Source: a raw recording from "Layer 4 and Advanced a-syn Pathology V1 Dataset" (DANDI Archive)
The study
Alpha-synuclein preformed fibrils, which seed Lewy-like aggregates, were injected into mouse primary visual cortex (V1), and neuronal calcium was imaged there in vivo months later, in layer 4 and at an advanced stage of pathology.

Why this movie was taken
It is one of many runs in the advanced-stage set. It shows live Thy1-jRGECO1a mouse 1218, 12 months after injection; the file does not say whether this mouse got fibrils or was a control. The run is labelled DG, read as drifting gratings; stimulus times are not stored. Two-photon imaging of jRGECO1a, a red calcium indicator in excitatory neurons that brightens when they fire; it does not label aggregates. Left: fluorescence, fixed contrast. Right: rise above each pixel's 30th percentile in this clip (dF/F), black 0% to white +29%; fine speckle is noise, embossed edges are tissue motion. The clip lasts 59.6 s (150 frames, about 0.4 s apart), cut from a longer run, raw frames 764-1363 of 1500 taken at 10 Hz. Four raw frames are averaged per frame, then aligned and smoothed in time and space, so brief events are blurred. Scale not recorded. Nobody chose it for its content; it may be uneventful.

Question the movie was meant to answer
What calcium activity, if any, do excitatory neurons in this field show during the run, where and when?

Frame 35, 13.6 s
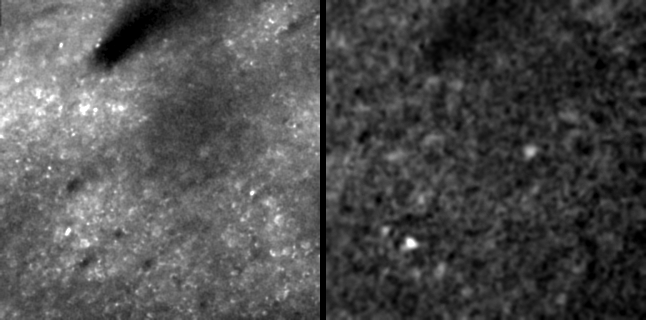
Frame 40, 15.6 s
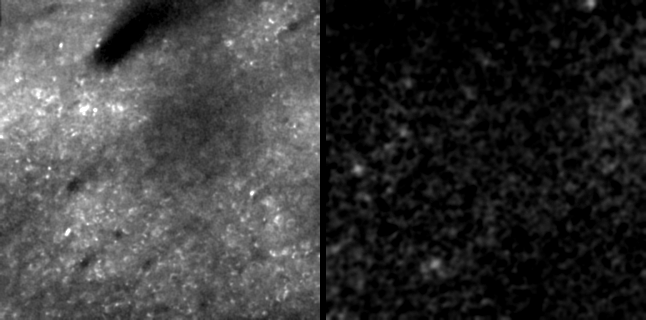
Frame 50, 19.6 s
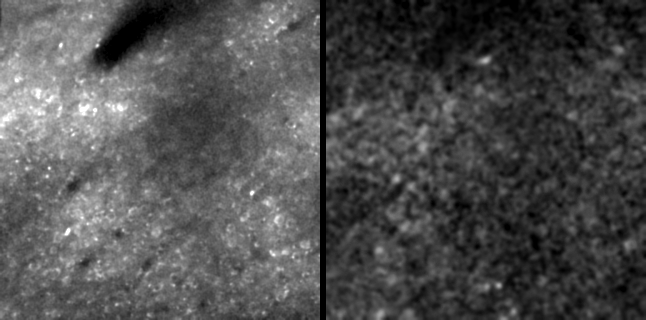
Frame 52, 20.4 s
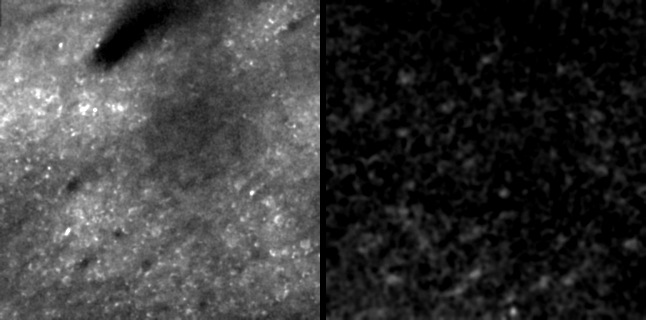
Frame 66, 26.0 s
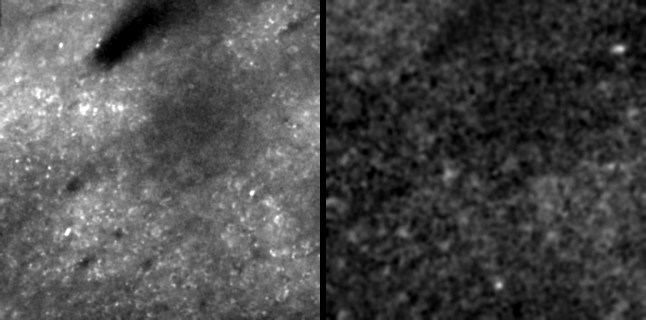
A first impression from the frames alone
The same group of neurons may re-fire about every 16 s. The frames show the site below and left of the dim centre raised at the same place near 26.8-27.2, 42.4 and 58.8 s, and the notes place it active near 10.8 s too. Left-margin activity accompanies it each time. The lower-left corner joins at 10.8-11.6 and 26.4-27.2 s, and one upper-right site joins at 27.2, 42.4 and 59.2 s. Onsets are therefore spaced about 16 s apart, although amplitude varies greatly: strongest at 27.2 s and weak at 42.4 s. The notes treated these as separate rounds and tested only a 4-s field rhythm. Established knowledge: orientation-tuned V1 neurons would fire together whenever a fixed-order grating sequence returned to their preferred stimulus. Inference: this may be a stimulus cycle, or a spontaneously replayed ensemble. The alignment was found after the fact, with four cycles at most, and some members also fire off-phase.

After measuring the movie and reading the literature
No reliable 16-second cycle in these neurons
A few mouse visual-cortex spots did flash about 16 seconds apart, but of 21 spots in the strongest flash only one returned clearly at both later times, so the repeats are better read as sparse firing tied loosely to a 4-second rhythm than as one group on a 16-second cycle.

Visual-cortex cells tuned to one grating should light up again when that grating returns. The first reader proposed that one group here re-fires every 16 s. The decisive tests, the stimulus log and the rest of the run, could not be done, and the tests that could be done mostly went against the claim.

The flashes themselves are real. Near 27 s a site left of and below the dim centre, left-margin sites and the lower-left corner brighten strongly (z 8-16), with shifts of at most 0.3 px. The corner and one left site also flash at 10.8 s, and the centre site again at 42.8 and 59.2 s.

But the group does not repeat. Of 21 spots active near 27 s, one returns clearly at both later times and none at all four times. The 10.8 s centre flash is a neighbouring spot, and the 59.2 s upper-right flash is a different spot from the earlier one. Across 95 active sites, similarity at 16 s is not significantly raised (z -1.1, 0.6, 1.9), and no 16-s peak appears in any of five other movies.

Some measurements lean the other way. Strong events are followed or preceded by another at 16 s in 31 of 179 chances, against 21 of 218 at 12 s and 16 of 163 at 20 s, and the 26.8 s pattern best resembles 10.8, 42.8 and 59.2 s. These were examined after the period had been chosen, and a rhythm in only 10% of sites would have been missed.

A shorter beat fits better, with reservations. Gaps between a cell's own events fall near multiples of 4 s in 25 of 31 pairs here and preferentially in all four other grating-labelled movies; in the one spontaneous clip the preference is not significant (22 of 37, p=0.17). Sixteen seconds is four such beats. After removing the field-wide signal, the preference survives in three of five grating-labelled movies, but not clearly in this one (11 of 15, p=0.07), where other periods do as well. The difference from the spontaneous clip is small. That gratings set this beat is an inference, since no times are stored.

Averaging and smoothing could not create such gaps; the one-minute excerpt, holding at most three 16-s intervals, makes chance alignments easy.

Tuned grating responses in this mouse line are published (PMC6181368), as are V1 ensembles with changing members (PMC8376248). The record reports no such result. The mouse's injection is unknown, so nothing here bears on alpha-synuclein. What remains is a weak, untested 16-s hint in a few spots.

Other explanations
1. Fixed grating order with a 16-s cycle driving a small subset (up to about 10% of ROIs): about 15%. For: the hints above (31 of 179 re-fires; template matches). Against: 1 of 21 members returns at both later times; no significant population peak; 0 of 5 other movies. Limit: an implanted 16-s rhythm was detected in 20% of ROIs at high amplitude (z 3.7-5.1) but not reliably in 10% (z 1.2-2.8).
2. Fixed order with a longer (32-s) cycle, cells answering also to the opposite direction: about 10%. For: 32-s peaks in 2 of 4 other DG movies (mouse 1127 z=4.1, 1160 z=2.5). Against: main z 0.2, 1226 -0.3, same-mouse DG 0.5.
3. Spontaneous ensemble replay every 16 s: about 3%. Against: membership does not repeat; spontaneous lag-16 z 0.5.
4. Motion, field-wide brightness or screen light: about 7%. Motion is unlikely (shifts at most 0.3 px; compact spots). Field-wide brightness does carry part of the 4-s signal in the main movie, since regressing it out weakens the effect; it cannot explain the strong single spots.

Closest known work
Nearest: PMC6181368 (opened, passages). Thy1-jRGECO1a mice, layer 2/3 V1, tuned responses to gratings in eight directions. Same indicator line, area and kind of stimulus; differs in anaesthesia and known stimulus times. Nothing is left as new here beyond an untested 16-s hint.
PMC8376248 (opened, passages): V1 ensembles recur in spontaneous and grating-evoked activity, with stable and transient members; healthy mice, one grating direction per mouse, random intervals.
PMC8643497 (opened, passages): two-photon imaging nine months after striatal fibril injection; raised activity and synchrony in somatosensory cortex; no gratings.
PMC4338011 (not opened, abstract): ensemble correlations in V1 under anaesthesia; related concept only.

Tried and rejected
- Circular-shift surrogates: turn slow drift into high z (same-mouse DG lag 4 z=14.2), so trial permutations and event jitter were used too.
- Implanted rhythm as positive control: sets the detection limit.
- Pixel template match: 10.8 s is carried by the left and bottom of the field only (right half r=0.002); masking three sites makes 30.0 s the best match.
- Sixteen-second phase sets: 2 of 20 nominally high, one of them the phase the reader chose.
- Three-event chains: no excess.
- Event-gap jitter test with and without the field-wide signal: 4-s preference weakens in the main movie.
- Data handling: averaging 4 raw frames (0.4 s) and 1-2-1 smoothing blur events but cannot create a 4- or 16-s gap, and the spontaneous clip was processed identically. The 59.6-s excerpt is the real limit: at most three 16-s intervals fit, and the last event lies at the clip's end.
- Not run, because impossible here: stimulus log, whole raw run, same cells in another run.

